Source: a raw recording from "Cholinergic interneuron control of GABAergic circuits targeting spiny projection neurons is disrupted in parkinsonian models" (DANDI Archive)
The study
The authors ask how striatal cholinergic interneurons, which release acetylcholine, act on the GABAergic interneurons that regulate spiny projection neurons, comparing healthy mice with Parkinson's disease models in ex vivo brain slices.

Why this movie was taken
It is one of many repeated trials imaging acetylcholine in control and model mice, not chosen for what it shows. This is a control male C57BL/6 mouse, 7-12 weeks old (mouse 1, slice 1, field 3, trial 3); 280 µm sagittal slice, striatum, two-photon excitation at 920 nm. GRAB-ACh3.0 is a membrane sensor that brightens when it binds extracellular acetylcholine. Left: fluorescence, fixed contrast. Right: dF/F against the 3 s before the pulse, -20% (black) to +150% (white). One electrical pulse is logged at 4.95 s, from a bipolar electrode outside the field. The clip runs 0-12.28 s, 240 frames, about 0.05 s apart. The disc is 50 µm across, 0.13 µm per displayed pixel; black corners and central dot are unscanned. Frames are smoothed over 3 frames and in space, so onset is slightly blurred in time; fine flicker is photon noise; motion and bleaching are uncorrected. No structures are labelled; any drug treatment is not stated here.

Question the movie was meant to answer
Does sensor fluorescence in this field change around a single electrical pulse, and if so when, where and for how long?

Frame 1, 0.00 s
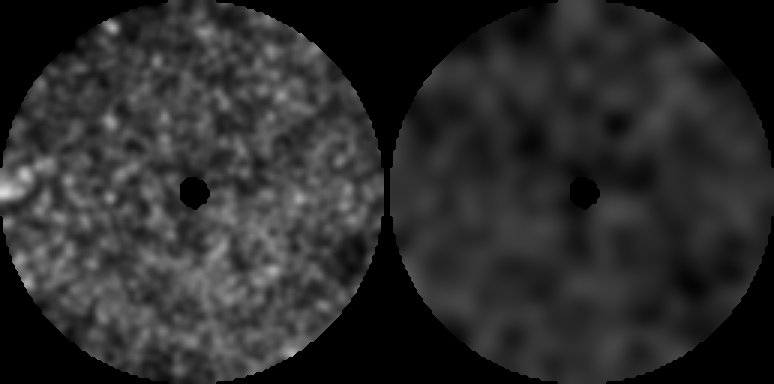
The striatum in this control slice is at rest, about five seconds before the pulse, with GRAB-ACh3.0 fluorescence near its baseline. The sensor sits in the membranes of cells that express it, and here it gives a fine, grainy signal through most of the 50 µm field, as expected for neuropil: tightly packed dendrites, axons and glial processes too thin to resolve. A brighter structure at one edge may be a strongly expressing process or cell, or autofluorescent material.

In striatum generally, most acetylcholine comes from sparse cholinergic interneurons, whose dense, branching axons release it from many varicosities. Many of these neurons fire spontaneously in slices, so some tonic acetylcholine may already occupy the sensor; a baseline-normalised map cannot show how much. Acetylcholinesterase normally clears the transmitter rapidly, while muscarinic autoreceptors restrain further release. Nicotinic receptors let acetylcholine excite several GABAergic interneuron types, which in turn inhibit spiny projection neurons.

The pulse will test how much acetylcholine local axons release when driven together, and how long it persists. For now the dF/F map shows only weak, patchy variation around baseline, much of it probably photon noise, and no clear local release site.

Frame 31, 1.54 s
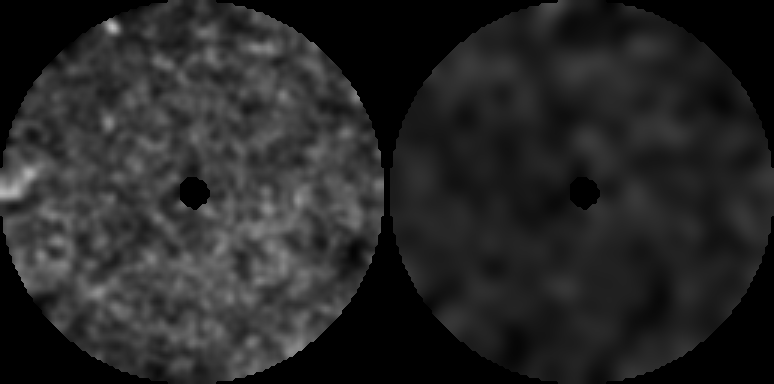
The striatum stays at rest, with no sign of a spontaneous acetylcholine release event: the faint patches in the dF/F map change place from sample to sample, and none grows, spreads or persists as a release site should. Cholinergic axons may still be releasing transmitter at a low, steady rate, or in amounts too small to rise above photon noise here.

GRAB-ACh3.0 fluorescence does sag slightly across the whole field, from a little above baseline toward it. A decline this even, starting with the recording, is probably sensor bleaching under the laser. A small fall in ambient acetylcholine could look the same, and this movie alone cannot separate them.

The bright edge structure and a dim patch near the opposite margin hold their places, so the tissue is stable. The dim patch is probably something that excludes sensor-bearing membrane, such as a cell body or a myelinated fibre bundle.

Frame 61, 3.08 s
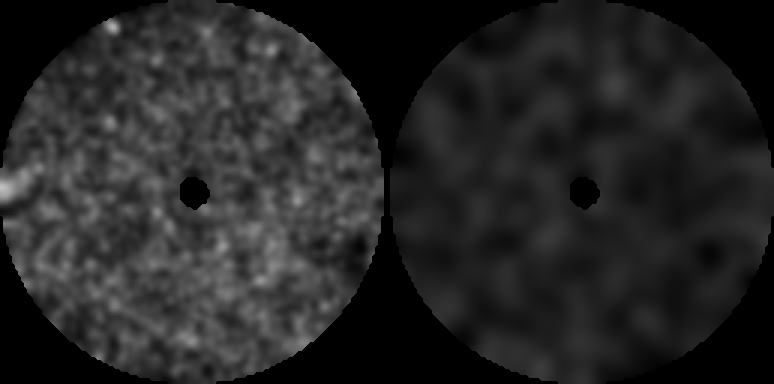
The striatum remains at rest, and no acetylcholine transient rises above the noise. Faint patches in the dF/F map come and go between samples without growing or spreading, and the sensor's fluorescence holds an even level across the neuropil. The earlier sag is no longer obvious, which would fit bleaching that slows after the first seconds of illumination. However, most of this interval falls within the 3 s used as baseline, so the map should average near zero here whatever the absolute level of acetylcholine.

A flat trace does not mean the cholinergic axons are silent. If the interneurons are firing spontaneously, as they often do in slices, their unsynchronised release, quickly hydrolysed by acetylcholinesterase, could blend into a steady background that this map cannot show. The bright edge structure and the dim patch opposite keep their places, so this quiet field is a usable reference for the pulse, still nearly two seconds away.

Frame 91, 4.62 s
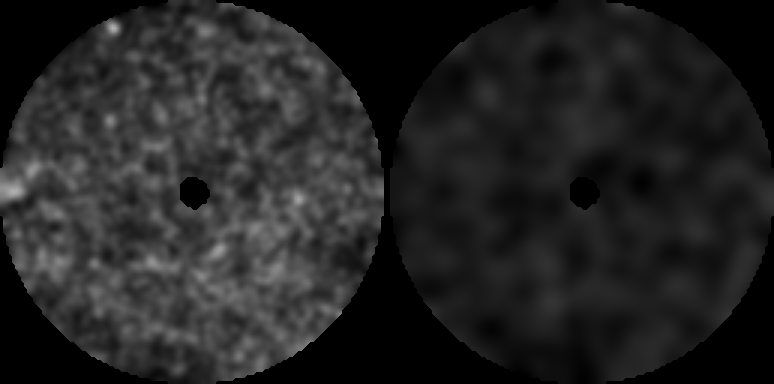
The striatum stays at rest up to about a third of a second before the pulse, with no acetylcholine release that stands out from noise. One patch near the margin of the dF/F map brightens at 4.37 s but is gone by 4.62 s, with no growth or spread. It is no stronger evidence than the rest of the flicker, and the dim edge of the field, where few photons are collected, exaggerates such noise.

The neuropil as a whole neither climbs nor clearly sinks, so any tonic release and its breakdown by acetylcholinesterase are probably balanced, although this interval still lies inside the baseline window. The bright edge structure and the dim patch opposite look a little softer at the end but remain in place; noise or a slight focus shift could explain that. A rapid, field-wide rise after 4.95 s would therefore stand out against this background.

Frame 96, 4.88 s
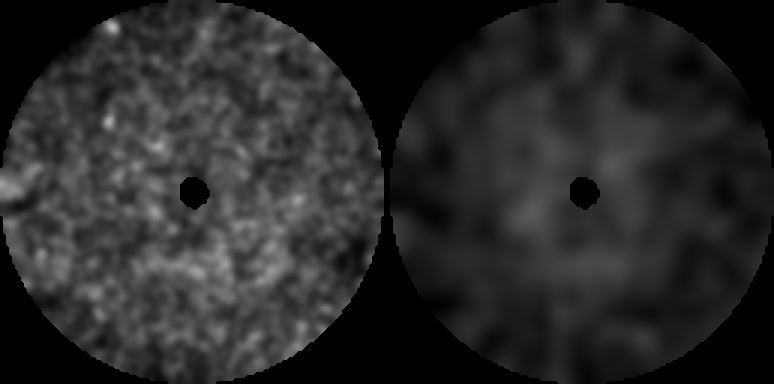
Acetylcholine probably begins to rise at the very end of this interval. The neuropil stays at baseline through 4.83 s, then at 4.88 s GRAB-ACh3.0 brightens over a broad central area, by roughly 10 to 25%, while the margins stay near baseline. The change is wider and more coherent than the earlier flicker, but it rests on one frame and needs to persist to count.

It appears about 0.07 s before the logged pulse, yet this does not show spontaneous release: the three-frame smoothing mixes in the next frame, whose acquisition probably spans the pulse. If so, the pulse has made cholinergic axons fire, and calcium entry at their varicosities is releasing acetylcholine within milliseconds.

The central shape should not be read as a release site. If the disc is scanned in an inward spiral, as its unscanned centre may suggest, the centre would be sampled last, after the pulse. A truly local or spontaneous release remains possible; the following frames should tell.

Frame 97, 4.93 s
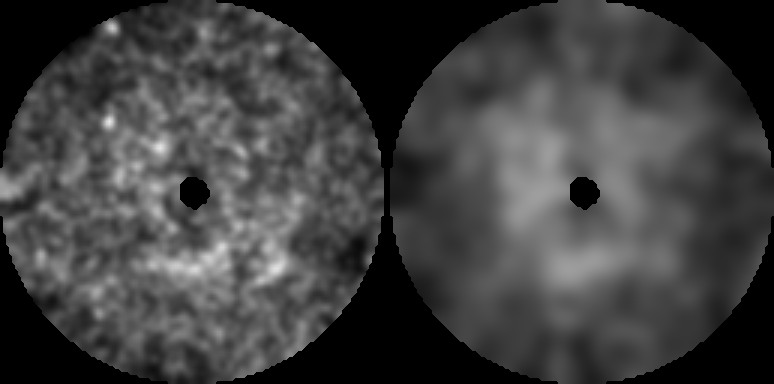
Acetylcholine release is now clear: the brightening that began at 4.88 s has persisted, strengthened and spread. GRAB-ACh3.0 reaches roughly 50 to 85% above baseline across the central neuropil and about 15 to 35% over much of the margin, so one-frame noise is ruled out. A rise this broad within 0.05 s fits many cholinergic varicosities releasing together, each with only a short distance for transmitter to diffuse, rather than spread from one source.

The frame label still just precedes the logged pulse, but smoothing draws in the following frame, so evoked release remains the likeliest cause. The strong centre may still reflect scan order; if so, the margins should catch up next.

Patches beside and below the centre, already faintly raised, are now the strongest, perhaps where varicosities are denser or more membrane carries working sensor. The bright edge structure barely responds, which favours autofluorescence or non-responsive sensor over a strongly expressing, responsive process.

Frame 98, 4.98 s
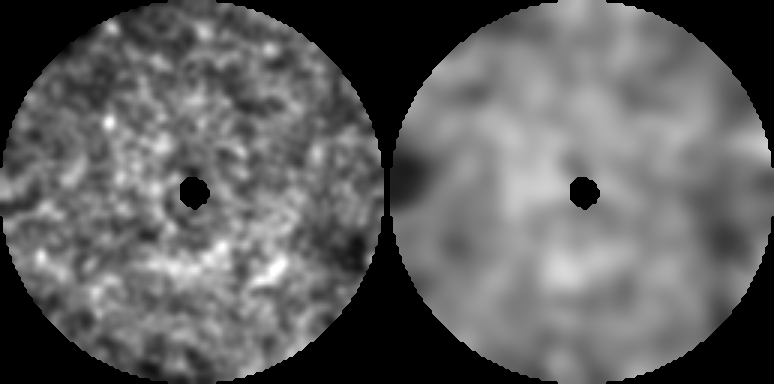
Acetylcholine is now raised across the whole field. The margins are catching up, as expected if the strong centre at 4.93 s came mainly from scan order. GRAB-ACh3.0 rises to roughly 60 to 85% above baseline over much of the outer neuropil, a larger gain than in the centre, which reaches about 80 to 110%. Cholinergic varicosities throughout the 50 µm disc therefore probably released together when the pulse drove their axons. Transmitter spreading outward from a central source is less likely, though a modest central excess remains.

The centre's slower gain could mean that release is ending, since one pulse should cause only a brief burst, but sensor kinetics and the three-frame smoothing also shape this rise. The patches beside and below the centre stay among the strongest, so they are probably real differences in release or responsive sensor.

The bright edge structure still barely responds, and the dim patch opposite lags well behind its surroundings, which fits little functional sensor in either. A strong spot at the far margin may be noise, because few photons are collected there.

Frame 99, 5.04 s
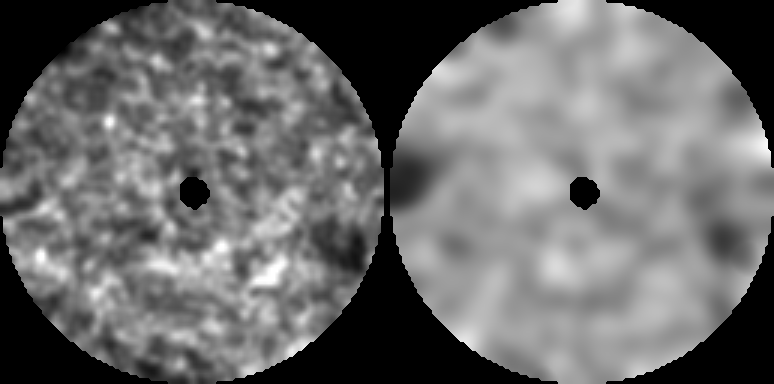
Acetylcholine-bound sensor is approaching a plateau, about 0.09 s after the pulse. The outer neuropil gains most, reaching roughly 80 to 100% above baseline, while the centre barely changes at about 85 to 110%. The margins have now nearly caught up, which further supports scan order as the source of most of the early central excess and weakens the case for a spreading source.

The burst of vesicle release from cholinergic varicosities is probably already over, since one pulse should drive it for only milliseconds. Fluorescence can stay high because GRAB-ACh3.0 is known to respond and unbind over tens to hundreds of milliseconds or longer, so a plateau does not mean release continues, nor does it reveal how fast acetylcholinesterase is working.

The patches beside and below the centre persist, while the bright edge structure and the dim patch opposite still barely respond. The far-margin spot also persists, but these smoothed frames share data, so noise remains possible.

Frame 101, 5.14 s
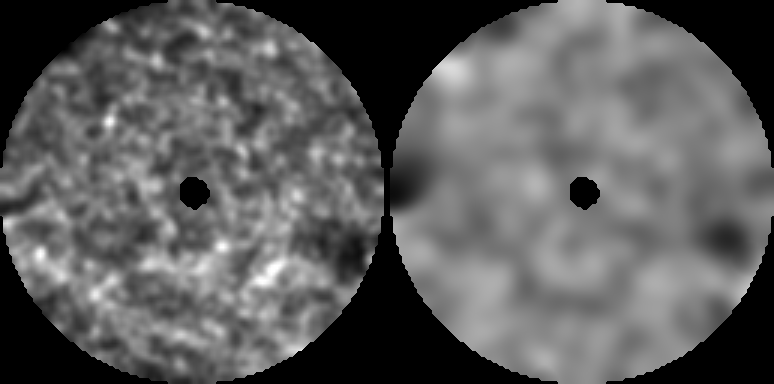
Acetylcholine is now being cleared faster than it is supplied, so the plateau at 5.04 s was in fact a brief peak. GRAB-ACh3.0 falls through 5.09 s to roughly 60 to 85% above baseline by 5.14 s, about 0.2 s after the pulse, in both centre and margins. A decline this widespread fits removal throughout the neuropil, probably by diffusion away from release sites and hydrolysis by acetylcholinesterase, with little replacement release. Transmitter draining outward from a central source should instead have kept the margins rising.

The fall is much slower than the rise. Sensor unbinding may contribute, so free acetylcholine could have dropped sooner than the fluorescence shows, but it need not set the pace alone: in other striatal slices, inhibiting acetylcholinesterase lengthens this sensor's evoked signal (PMC13449880), while modelling gives diffusion the leading role close to release sites (PMC8878708). Muscarinic autoreceptors could be restraining further release, but nothing here tests that.

The patch beside the centre remains slightly raised, while the one below blends into its surroundings. The far-margin spot has faded as another margin patch brightens, which favours noise for both. The bright edge structure and the dim patch opposite still respond least.

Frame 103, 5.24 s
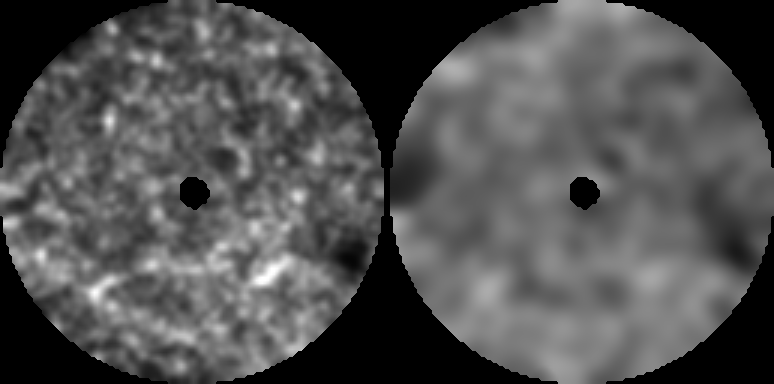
Acetylcholine clearance continues, with no sign of a second round of release. About 0.3 s after the pulse, GRAB-ACh3.0 has fallen again, steadily through 5.19 s, to roughly 40 to 60% above baseline over the centre and upper neuropil. Since the peak at 5.04 s, each 0.1 s has removed about a fifth to a quarter of the remaining signal. This fits a simple exponential decay, as expected when transmitter is removed by diffusion and acetylcholinesterase and the sensor then unbinds; which step sets the pace cannot be told here.

The fall is no longer quite even. Neuropil toward the lower margin, also brighter in raw fluorescence, still averages about 63%, against 53% in the upper neuropil. Both peaked at nearly the same height, 87 and 90%, so the lower neuropil is not carrying over a larger response: its signal is declining more slowly. Slower clearance, some continued release or a local movement could do this, and the difference needs to persist.

The patch beside the centre no longer stands out. The weakly responding zone at the dim patch now stretches inward as a band, probably noise or slight tissue movement rather than locally faster clearance.

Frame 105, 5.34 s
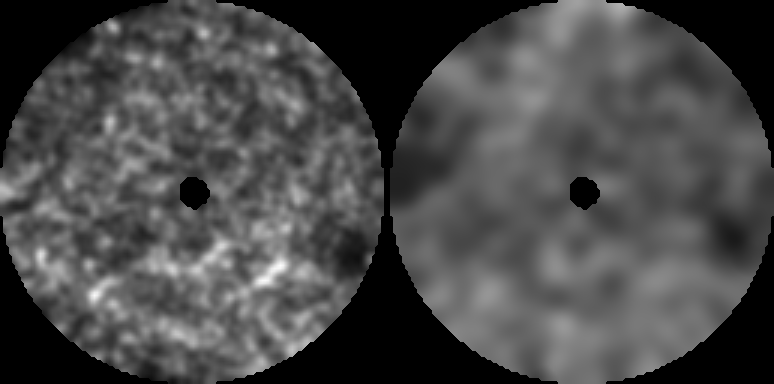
Acetylcholine-bound sensor keeps declining, with no field-wide renewed release. About 0.4 s after the pulse, GRAB-ACh3.0 is down to roughly 30 to 45% above baseline across the centre and much of the upper neuropil. The loss is smaller than in the preceding 0.1 s, which still suits a roughly exponential decay as acetylcholine is removed and the sensor unbinds.

Neuropil toward the lower margin also falls but stays higher, at about 45 to 60%, so its modest excess has now persisted. Because this region peaked no higher than the upper neuropil, slower decline rather than a larger initial response accounts for the excess. Slower clearance or a little lingering release could be the cause, and a local shift in focus is not excluded.

The weakly responding band beside the dim patch has shrunk back to a compact spot, which supports noise or slight movement rather than faster local clearance. The low zone around the bright edge structure has widened into adjacent neuropil, but noise is strong at this margin, so it needs to persist.

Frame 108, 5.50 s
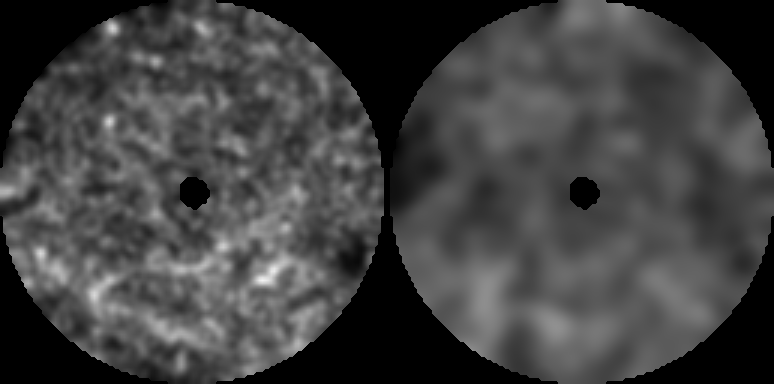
Acetylcholine-bound sensor continues to decline without field-wide renewed release, and the striatum is still above its resting level about 0.55 s after the pulse. GRAB-ACh3.0 has fallen to roughly 20 to 35% above baseline across the centre and much of the upper neuropil. This 0.15 s removed about a fifth of the remaining signal, where 0.1 s was enough before, so the decay is slowing. Sensor unbinding or some lingering acetylcholine could cause that.

Neuropil toward the lower margin remains higher, at about 35 to 55%, now in uneven patches. Its excess of about 10% of baseline fluorescence has held almost steady since 5.24 s while both regions fell, which points to slower clearance or a little prolonged release there, unless the tissue has shifted slightly. A patch in the upper neuropil, on the side of the bright edge structure, also lags, at about 45%, around a bright punctum.

The dim patch is losing contrast because its surroundings are falling toward its weak response. The low zone beside the bright edge structure has persisted and is near baseline, so flicker alone is less likely; sparse functional sensor or slight tissue movement could explain it.

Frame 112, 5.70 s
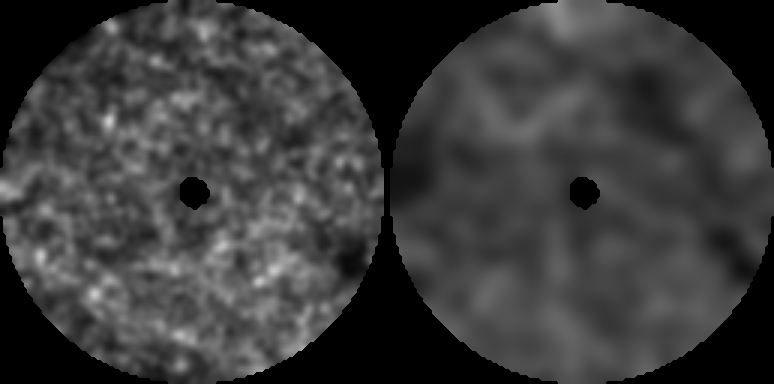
Acetylcholine-bound sensor keeps falling, but more slowly. By 5.70 s, about 0.75 s after the pulse, GRAB-ACh3.0 is roughly 15 to 30% above baseline across the centre and much of the upper neuropil, still short of rest. These 0.2 s removed only about a quarter of the remaining signal, whereas early in the decay nearly that much went every 0.1 s, so the slowing at 5.50 s is confirmed. Slow sensor unbinding, residual acetylcholine or resumed tonic release could each produce it, and this trace cannot separate them.

Neuropil toward the lower margin falls to about 25 to 40%, and its excess over the upper neuropil has shrunk by more than half, so whatever slowed its decline is not building up. The patch in the upper neuropil, on the side of the bright edge structure, now lags most clearly, at about 40%. Its bright punctum also keeps more of its response than the neuropil around it, so delayed local clearance or unbinding is possible, as is a slight focus shift. A brighter patch at the opposite margin is probably edge noise.

The low zone beside the bright edge structure persists. The dim patch has regained contrast near baseline, so its loss at 5.50 s was probably noise; a new low area in the upper neuropil may be noise too.

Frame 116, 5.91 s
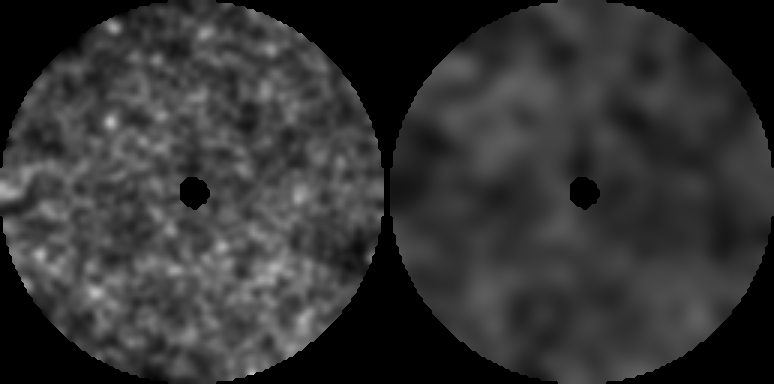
Acetylcholine-bound sensor falls closer to rest without field-wide renewed release, but at about 0.95 s after the pulse the neuropil has not fully recovered. GRAB-ACh3.0 now averages about 17% above baseline. A third of the remaining signal went in these 0.2 s, against a quarter in the preceding 0.2 s, so the slowing seen since about 5.4 s is easing. A single slow tail from sensor unbinding would not speed up again; a brief spell of extra acetylcholine or a slight focus shift during the slow stretch fits better, though neither is shown.

Neuropil toward the lower margin is down to about 20%, close to the 19% of the upper neuropil, so its delayed decline has nearly run out. A patch in the upper neuropil, on the side of the bright edge structure, stays at about 25 to 35%. Its outline changes from sample to sample, but its excess of about 15% has lasted since about 5.3 s, well beyond the flicker, so acetylcholine or bound sensor may be lingering around the bright punctum there. The bright patch at the upper margin fades, which supports edge noise, while the low zone beside the bright edge structure persists.

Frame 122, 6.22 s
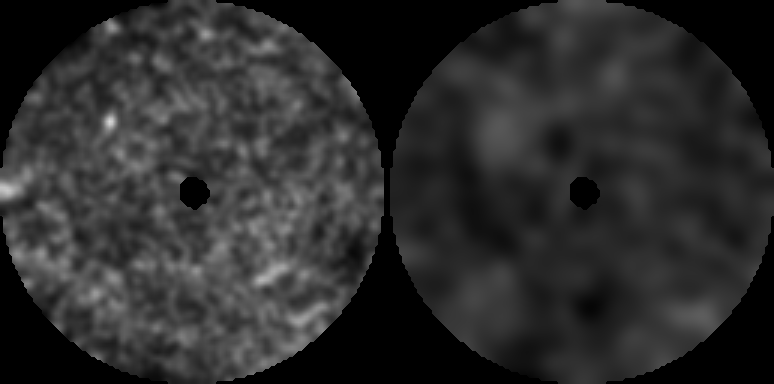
Acetylcholine-bound sensor is now close to its resting level. About 1.25 s after the pulse, GRAB-ACh3.0 averages about 8% above baseline over the neuropil, half its level 0.3 s earlier, and no field-wide renewed release appears. Clearance and sensor unbinding are therefore nearly complete, with a small tail left. The lower neuropil's excess has shrunk to scattered patches that barely stand out.

The patch in the upper neuropil is an exception: it stays at about 30% and draws into a compact spot over a small bright punctum in the raw fluorescence. Having outlasted its surroundings for about 0.9 s, it is more than flicker. Prolonged local release, slower clearance or slower unbinding is possible, but a slight tissue or focus shift may be enough. The bright edge structure changes shape and its neighbouring low zone weakens, while short bright streaks appear in the lower neuropil, which also fits such a shift.

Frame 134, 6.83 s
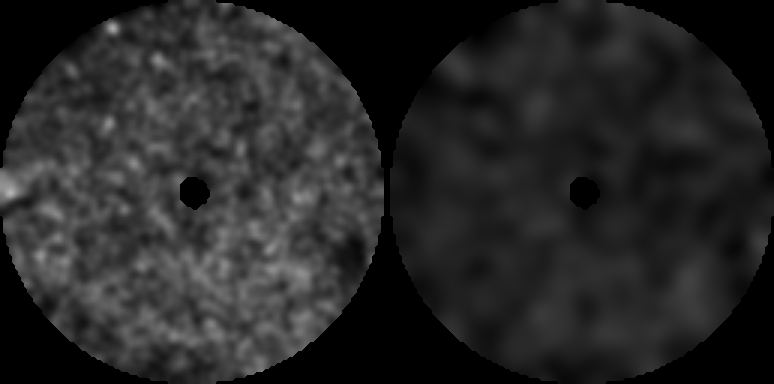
Acetylcholine-bound sensor has returned to about its resting level across most of the neuropil, roughly 1.9 s after the pulse. GRAB-ACh3.0 averages about 2% above baseline, and its patches now come and go much as they did before stimulation, so the evoked release has been cleared without a detectable second wave. Any tonic release may have resumed, but this map cannot show it.

The upper patch drops from about 30% at 6.22 s to near its surroundings at 6.32 s, and later spots near it appear only briefly and change shape. It had lasted too long for flicker, yet a loss this abrupt is faster than the sensor declined anywhere else in this field, so a slight tissue or focus shift probably shaped its end. The short streaks in the lower neuropil dim but stay faintly visible, as a fixed sensor-bearing process would.

A weak excess of roughly 10 to 25% keeps reappearing in neuropil toward the lower margin, near the dim patch. It could be the remnant of the slower decline there, slow sensor unbinding or slight tissue movement.

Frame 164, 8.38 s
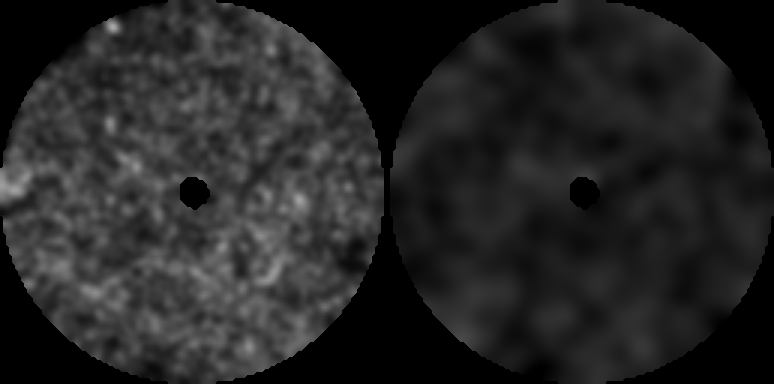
The striatum shows a small late brightening, then settles at rest by about 3.4 s after the pulse. Field-average GRAB-ACh3.0 rises from about 2% above baseline at 6.8 s to 6% at 7.04 s, falls back by 7.3 s, and then holds a second, broader hump of 4 to 5% until about 7.9 s before reaching baseline near 8.3 s. Resting fluctuations are about 1%, so this is more than photon noise. It is largest toward the lower margin, where the neuropil reaches about 12%, and is less than a tenth of the evoked response. Weak, unsynchronised release as interneurons resume firing could produce it, but so could a slight focus shift, so it is not a secure second release.

In other studies, cholinergic interneurons can pause after synchronous activation. A pause that lowered tonic acetylcholine might pull the sensor below baseline, but no field-wide, sustained dip stands out. The map is a little darker in the last samples, within the range that noise or bleaching could produce, so a small or brief pause remains possible.

A short, curved bright process in the lower neuropil recurs in the raw fluorescence. It is probably a sensor-bearing process drifting slightly in focus.

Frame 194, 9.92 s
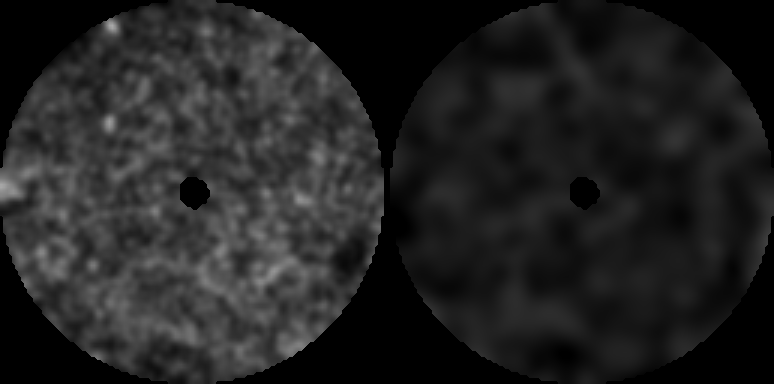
The striatum shows no new acetylcholine release between 8.4 s and 9.9 s, about 5 s after the pulse. GRAB-ACh3.0 drifts evenly downward across the field, from about baseline at 8.38 s to 3 or 4% below it, without a distinct dip and recovery. The slight darkening noted at 8.38 s has therefore grown, but as a slow slide rather than the sharp, reversible drop expected if the interneurons paused. Bleaching probably explains it, though a gradual fall in tonic acetylcholine would look the same.

A faint patch near the upper margin, about 10 to 20% above baseline, appears at 9.40 s and again, reshaped, at 9.66 s, but is gone by 9.92 s. Its dim position makes noise more likely than local release.

The lower neuropil no longer holds a consistent dF/F excess, although its raw fluorescence is still brighter. That standing brightness probably reflects more sensor-bearing membrane or better light collection, rather than acetylcholine lingering from the pulse.

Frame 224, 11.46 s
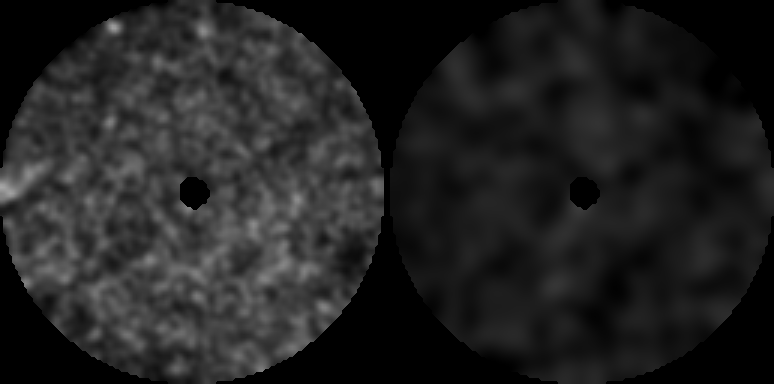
The striatum stays at rest to about 6.5 s after the pulse, with no second acetylcholine release and no delayed drop. GRAB-ACh3.0 remains at baseline or a few percent below it across the neuropil. That small deficit neither deepens nor recovers clearly, which fits slow bleaching better than a cholinergic pause, although a slight fall in tonic acetylcholine could look the same.

One faint patch between the centre and the margin, about 10 to 15% above baseline, recurs in nearly the same place from 9.92 to 10.43 s and is gone by 10.69 s. A weak, unsynchronised release from a few varicosities is possible, but its changing outline and flicker-sized amplitude make noise more likely.

The bright edge structure alternates between compact and slanted shapes without a matching dF/F response, so slight tissue movement or focus drift probably continues. The evoked transient therefore remains the only clear release event so far.

